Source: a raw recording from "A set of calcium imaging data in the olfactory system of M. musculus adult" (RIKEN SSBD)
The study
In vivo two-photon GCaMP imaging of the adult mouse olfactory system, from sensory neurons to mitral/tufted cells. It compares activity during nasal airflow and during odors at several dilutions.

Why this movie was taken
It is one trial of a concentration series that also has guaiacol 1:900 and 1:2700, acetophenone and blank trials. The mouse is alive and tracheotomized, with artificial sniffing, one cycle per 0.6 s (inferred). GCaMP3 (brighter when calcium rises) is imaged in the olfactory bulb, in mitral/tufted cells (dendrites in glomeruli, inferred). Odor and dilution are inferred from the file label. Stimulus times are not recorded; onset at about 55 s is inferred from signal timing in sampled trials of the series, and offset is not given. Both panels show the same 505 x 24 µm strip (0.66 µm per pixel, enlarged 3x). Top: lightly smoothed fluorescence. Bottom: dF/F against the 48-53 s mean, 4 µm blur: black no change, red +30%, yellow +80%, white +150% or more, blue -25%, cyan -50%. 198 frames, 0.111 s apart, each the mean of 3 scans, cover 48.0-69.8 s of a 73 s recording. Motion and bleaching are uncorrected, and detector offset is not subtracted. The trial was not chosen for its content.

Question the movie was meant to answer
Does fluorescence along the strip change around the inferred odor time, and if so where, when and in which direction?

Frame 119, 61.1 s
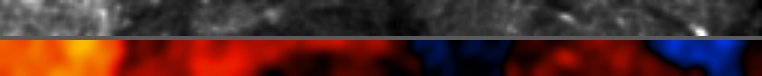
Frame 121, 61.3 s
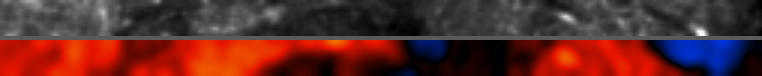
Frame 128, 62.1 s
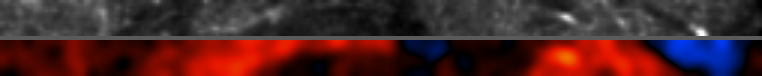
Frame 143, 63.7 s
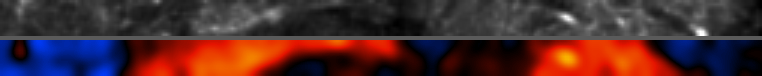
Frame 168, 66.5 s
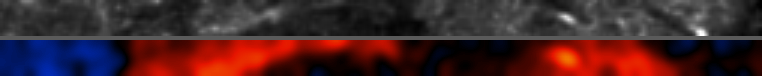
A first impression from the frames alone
Excitation flips to lasting suppression in the first glomerulus as its neighbours gain activity. GCaMP3 in the first territory falls from about 48% at 61.6 s through baseline near 62.3 s, and is 10-15% below baseline by 63.7 s. Over the same 1-2 s the second and third territories rise by 10-15%. The flip fills the territory to its sharp edge, so it belongs to the glomerulus rather than to tissue position. Per the notes, both weaker guaiacol trials repeat the exchange and the no-odor trial does not. Post-odor inhibition of mitral/tufted cells is known. The less expected part is that neighbours gain activity when odor has probably ended. Inference: loss of strong drive may release neighbours from lateral inhibition, or lingering odor may favour receptors of higher affinity.

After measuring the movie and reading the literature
One glomerulus goes quiet as neighbours stay active
In three of three guaiacol trials one glomerulus of a mouse olfactory bulb falls quickly when the odor appears to end while a neighbour brightens, but that neighbour also brightens in the one no-odor trial, where the first glomerulus hardly changes, so the first one's silence is probably not the main reason.

First, what is missing or went against the finding. There is no odor or valve record, no sensory-terminal imaging and no repeated blank, so no cause can be tested. The one blank trial is not silent: T2 brightens, T3 and R dim, and they reverse near 62.5 s.

What is seen: in the main movie T1 is strongly excited, then goes from +0.35 at 61.5 s to -0.06 at 62.5 s and stays near -0.15 until the excerpt ends. The fall stops at the territory's edge. T3 rises from 0.23 to 0.37. T1 falls and T3 rises in 3 of 3 guaiacol trials, beyond any pre-odor step. T2's gain is weak in 2 of 3 trials and absent at 1:2700. Motion and saturation do not explain T1 or T3; scan averaging cannot create opposite signs in separate territories, but it blurs timing.

Does T1's silence release T3? T3's step is +0.16, +0.14, +0.13 and, in the blank, +0.11, while T1's fall is 0.48, 0.50, 0.21 and 0.05. T1 is therefore probably not the main cause. This rests on a single blank. The blank step equals 67-80% of the guaiacol step in decoded dF/F but 53-63% in absolute fluorescence, and detrending makes the guaiacol steps less uniform. R's recovery exceeds the 95% null bound in only 3 of 5 trials, and M rises in the blank but in 1 of 3 guaiacol trials. A shared suppression that lifts at offset is possible, not shown. Two timing measures disagree about whether T1 or T3 moves first.

T1's undershoot early after offset is -0.14, -0.12 and -0.06, against -0.03 in the blank; late at 1:2700 it equals blank drift. T3 undershoots after strong acetophenone drive, but M, driven as hard, barely does, and T2 undershoots in 0 of 3 guaiacol trials. Adaptation or local inhibition is plausible, not proven.

T2 and T3 outlast the pulse longer at stronger dilutions (T2 half-peak 7.8, 3.6, 2.5 s). Lingering odor fits, but file order follows dilution order, so the two are confounded.

Nearest opened paper: PMC8059884, slow-returning glutamate input and suppression through reduced drive. PMC4219419 reports mitral off-responses. What is left is opposite offset behaviour in neighbouring territories of one mouse, a case of a known kind. The source paper could not be read. The practical result is that this blank cannot serve as a silent control.

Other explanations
1. Release of T2/T3 from inhibition by T1 (first reader), about 15% as main cause. For: coincident timing. Against: T3's step with little T1 loss in blank; T2 does not gain at 1:2700 despite a 0.21 T1 fall. Timing does not decide: logistic half-times put T3 before or with T1, but first 3-sd departures put T1 first at 1:900 and 1:2700 (0.14 vs 0.26 s, 0.09 vs 0.32 s) and T3 first at 1:300 and in blank. I no longer use timing as evidence. In blank, T3's rise could instead be release from T2 or unseen glomeruli.
2. Lingering odor alone, about 20%. For: persistence. Against: steady levels before offset (T3 0.20/0.17/0.06; T2 0.34/0.26/0.23) never reach 0.37 and 0.42, unless adaptation or dose history matters.
3. Flow switch, solvent or contaminated blank: open, can produce the T3 part; T2 in the blank resembles weak guaiacol. T2 is -0.09 during acetophenone, so acetophenone carry-over is unlikely.
4. Motion, bleaching, averaging or display: under 5% for the T1 fall and T3 rise. Shift <=0.4 px in guaiacol and blank; the acetophenone jump of up to 199 px was a misfit, since flanking regions move <=0.5 px. Drift can explain late T1 at 1:2700. Focus was not tested directly.

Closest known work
Nearest opened: PMC8059884 (passages). Glutamate input to mitral/tufted dendrites includes prolonged increases that return slowly after offset and slow facilitating rises; suppression is partly attributed to reduced drive, e.g. sensory adaptation. Same: slow post-offset persistence, drive-based suppression. Left as new: opposite offset behaviour in adjacent territories in one strip, with a non-silent blank.
PMC4219419 (passages): mitral cells occasionally show off-responses; none detected in almost 1000 tufted cell-odor pairs. Single cells, no such comparison.
PMC3578271 (passages): juxtaglomerular neurons with offset and inhibited responses; interneurons.
PMC6397952 (passages): some mitral/tufted cells respond to concentration decrements; single-sniff spiking.
PMC11908152 (passages): excited, suppressed and non-monotonic mitral/tufted glomeruli; concentration curves, not offset.
PMC3610170 (passages): apparent offset responses from sniff bursts in awake mice; here sniffing is artificial.
PMC7335155 (passages): receptor-level antagonism; background.
PMC6367436, PMC4972542: not opened, abstracts only; lateral inhibition.

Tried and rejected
Rechecked after first hand-in: wider null windows, four gap lengths, gray panel, absolute fluorescence, detrending, departure times, drive versus undershoot, acetophenone motion. T3's rise in guaiacol and blank survives gaps of 0.6-2.1 s (smallest 0.066-0.07, blank and 1:2700). T2's gain does not survive: Gua900 goes from +0.08 to -0.04 as the gap lengthens; Gua300 stays +0.05 to +0.08.
Withdrawn or narrowed: 'R recovers at offset in every trial' (3 of 5 exceed the 95% bound); 'T3 not later than T1'; 'undershoot follows drive' (fails for T2 and weakly for M); 'blank subtraction leaves noise' (depends on units).
Logistic fits for T2, M and R were poorly constrained. T1 sniff rhythm: 0.078 to 0.034-0.039 at 1:300, 0.075 to 0.037-0.048 at 1:900, 0.075 to 0.061-0.063 at 1:2700, blank 0.071 to 0.065-0.069.
Processing: 3-scan averaging (0.111 s) and one-sniff smoothing blur timing to a few tenths of a second and could hide order, but cannot make opposite changes in separate territories. The 4 um blur mixes only the edges. The excerpt ends at 69.8 s, so recovery is unseen and 'lasting' means about 7-8 s. Dividing by a 48-53 s baseline without offset subtraction scales sizes, not signs.

